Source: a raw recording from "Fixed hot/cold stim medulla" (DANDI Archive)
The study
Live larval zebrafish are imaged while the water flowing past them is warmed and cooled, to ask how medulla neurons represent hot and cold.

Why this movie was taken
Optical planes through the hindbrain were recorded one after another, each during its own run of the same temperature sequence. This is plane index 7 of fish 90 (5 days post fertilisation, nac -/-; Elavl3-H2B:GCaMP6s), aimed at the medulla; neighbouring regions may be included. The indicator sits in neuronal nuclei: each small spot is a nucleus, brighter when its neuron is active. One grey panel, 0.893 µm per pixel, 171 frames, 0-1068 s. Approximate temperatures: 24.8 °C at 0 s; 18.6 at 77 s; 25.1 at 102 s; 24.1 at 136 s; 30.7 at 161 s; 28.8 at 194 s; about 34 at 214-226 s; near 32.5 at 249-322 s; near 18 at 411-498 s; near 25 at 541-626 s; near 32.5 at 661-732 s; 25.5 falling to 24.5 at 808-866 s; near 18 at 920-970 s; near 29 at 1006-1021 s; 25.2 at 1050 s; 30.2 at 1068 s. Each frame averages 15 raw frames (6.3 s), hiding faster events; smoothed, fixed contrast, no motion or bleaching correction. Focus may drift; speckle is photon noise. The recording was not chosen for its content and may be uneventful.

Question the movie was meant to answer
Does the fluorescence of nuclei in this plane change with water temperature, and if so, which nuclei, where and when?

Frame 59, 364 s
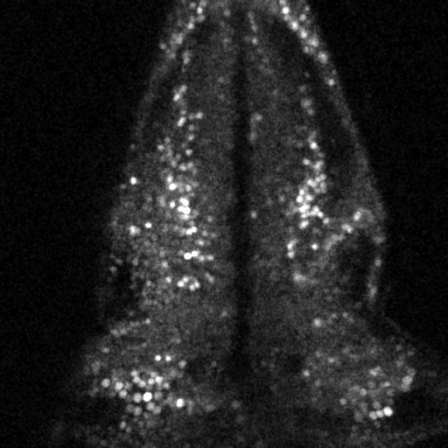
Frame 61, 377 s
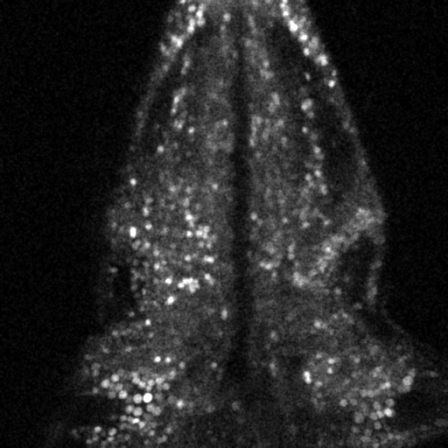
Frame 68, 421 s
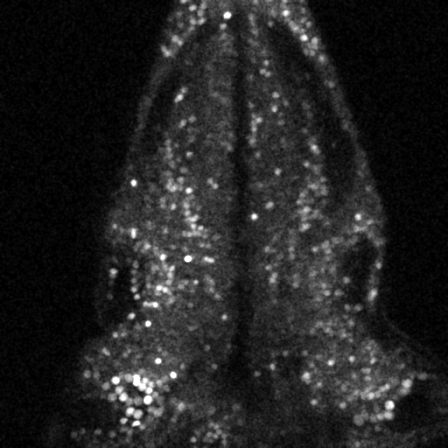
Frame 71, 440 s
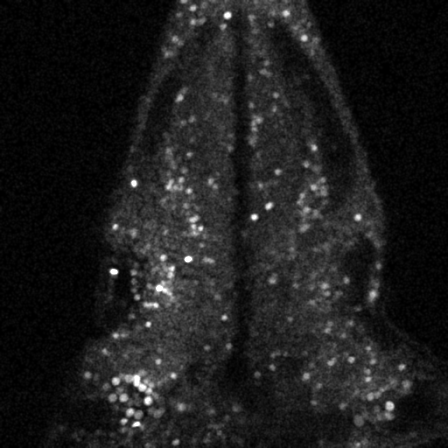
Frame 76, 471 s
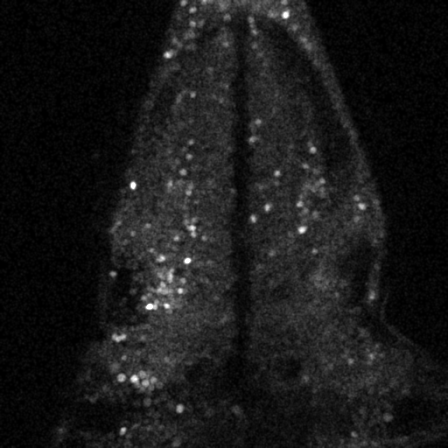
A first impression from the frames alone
Large rostrolateral neurons are active when water cools out of heat, not when it cools from neutral. Frames: the group brightens bilaterally at 358-421 s and again from about 760 to 823 s, each time as water leaves about 32.5 °C. It gives no comparable response when water cools from about 25 to 18 °C (57-88 s and 911-942 s). This is the opposite context dependence to the cold patch. The nuclei are visibly larger and rounder than medulla nuclei, so they may belong to another cell class or region, perhaps cerebellar. Inference: a heat-offset, relief or thermal-history signal is possible. Their brightness near 283-302 s in steady warmth, and recurring depth shifts, weaken this.

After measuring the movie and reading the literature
Zebrafish brain cells active after strong heat
In one larval zebrafish, most of the neurons counted in a cluster on each side of the front hindbrain were active when water cooled from 32 °C, but nearly silent when it cooled from 25 °C; many were also active during the heat itself, and the cause is unknown.

Not testable here, first: whether it occurs in a second fish at matched depth, whether it follows swimming, and which cells these are. No tail recording, volume or atlas registration exists.

What is seen: a cluster of nuclei on each side of the front hindbrain is bright when water cools from about 32 °C and nearly dark when it cools from 25 °C. In 44 of 57 nuclei the weaker response out of heat was more than twice the stronger response from neutral; in the adjacent plane of the same fish, recorded in its own run, 42 of 49. Mean traces of the two runs correlate at 0.92-0.93. One of five other movies repeats it; the rest are at other depths or unusable. The boxes were chosen on the main movie's own contrast, so plane 8 is the fairer count.

Measurements against the simple reading: only 28 of 57 and 31 of 49 nuclei prefer cooling to the preceding heat in both cycles. The cooling-preferring mean is already at 18-31 % of its peak when cooling begins. On the right in plane 8, steady heat is about as effective as cooling. The nuclei are barely wider than others.

Could imaging produce it? Averaging over 6.3 s hides fast events but cannot create changes lasting a minute, and there is no projection in the movie; I used one only to find nuclei. The single plane is the real risk: it moves with temperature, and group brightness correlates with displacement (0.41 and 0.48). The active main image matches quiet plane 8 better than its own quiet images. In plane 8 during the second cooling from neutral, nuclei are detectable at the active cells' positions (70 and 78 % positive centres) and dim, 0.075/0.107, although those positions reach 0.368/0.311 out of heat. Within the main movie that check is weaker (43 % on the left), and plane 8's own left cells are not convincingly found then. Focus is therefore unlikely as the main cause, but open for some cells.

Timing hints at an offset: half-rise came 49-55 s after cooling began in the four ramps, at different temperatures; yet after the 34 °C step it was 44 and 25 s. A delayed response to heat dose, or arousal and swimming, would look similar. 'Relief' and a cerebellar identity are not shown.

The nearest paper opened describes slow cooling-responsive and non-linear thermosensory neurons; what is left as new is the comparison between cooling from heat and from neutral in this cluster of one fish. Two possibly closer papers could not be read.

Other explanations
(1) Focus or displacement hides the cells: about 15 % as the main cause. For it: the plane moves; main at 360-430 s matches quiet plane 8 (0.60 left and right at 0-50 s) better than its own quiet images (0.22-0.37 left, 0.25-0.44 right); in main at 875-920 s left, only 43 % of positions have a positive centre (contrast z 2.8); plane 8's own active left cells are not convincingly found at 875-920 s (r 0.23 against a null of 0.12). Against it: in plane 8 at 875-920 s, at the positions of the active main cells, nuclei are detectable (contrast z 6.3 left, 7.8 right; 70 and 78 % positive centres) and dim (0.075/0.107, resting 0.067/0.071), while the same positions reach 0.368/0.311 at 360-430 s. It covers most, not all, cells.
(2) Delayed response to heat dose, about 25 %: supported by activity in steady 32.5 °C; not excluded.
(3) Swimming, arousal or muscle action tied to heat, about 20 %: no tail recording; not testable.
(4) Cooling rate or size. From the recorded temperatures, cooling from neutral (5-6 °C at about 0.11 °C/s) was slower and smaller than the first ramp (14 °C, 0.16 °C/s), but faster than and nearly as large as the second (6.8 °C, 0.09 °C/s), which still gave a response. Unlikely alone.
(5) Tuning to a temperature near 25-28 °C on cooling: weakened by the tiny response to 29 to 25 °C and by the responses near 32 °C, but not fully excluded.
(6) Bleaching or order: unlikely, since the group is silent before, between and after the responses.

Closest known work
Nearest opened: PMC10310322 (passages): brain-wide two-photon imaging of larval zebrafish with the same nuclear indicator and random heat stimuli. Same: temperature-driven neurons with distinct receptive fields, including slow cooling-responsive ones (enriched in the forebrain) and non-linear ones. Differs: heat stimuli from a laser; the passages read give no comparison of cooling from heat with cooling from neutral and no rostrolateral cluster. What is left as new is that comparison, in these cells of one fish.
PMC12151342 (passages): behaviour and modelled mixed-selectivity neurons at 25-28 °C; context matters, no such cluster in the passages read.
PMC10368569 (passages): cerebellar anatomy only.
PMC7299501 (cerebellar dynamics, cited for thermal operant conditioning) and PMC5985529 (heat circuits): not in the open collection; leads only, and either could already report this.

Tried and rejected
Pure offset reading for the whole group: rejected, 28 of 57 and 31 of 49 only. Focus loss as full explanation: disfavoured with plane 8 as depth reference; the within-movie check was inconclusive. Fixed absolute temperature at onset: not constant. A fixed delay after every step down: not constant once the 34 °C step is included. Earlier statements of mine withdrawn: that the rise begins with cooling in all events, that cooling from neutral was about as fast as the first ramp, and that activity outlasts the ramp by a minute. Fish 89: planes unmatched, not a true negative. Plane 1: unusable. Nucleus size as class marker: too small a difference. Selection: the boxes were drawn from the main movie's cooling-out-of-heat minus cooling-from-neutral difference image, so counts there are biased upwards; plane 8 used the same boxes without that selection on its own data.

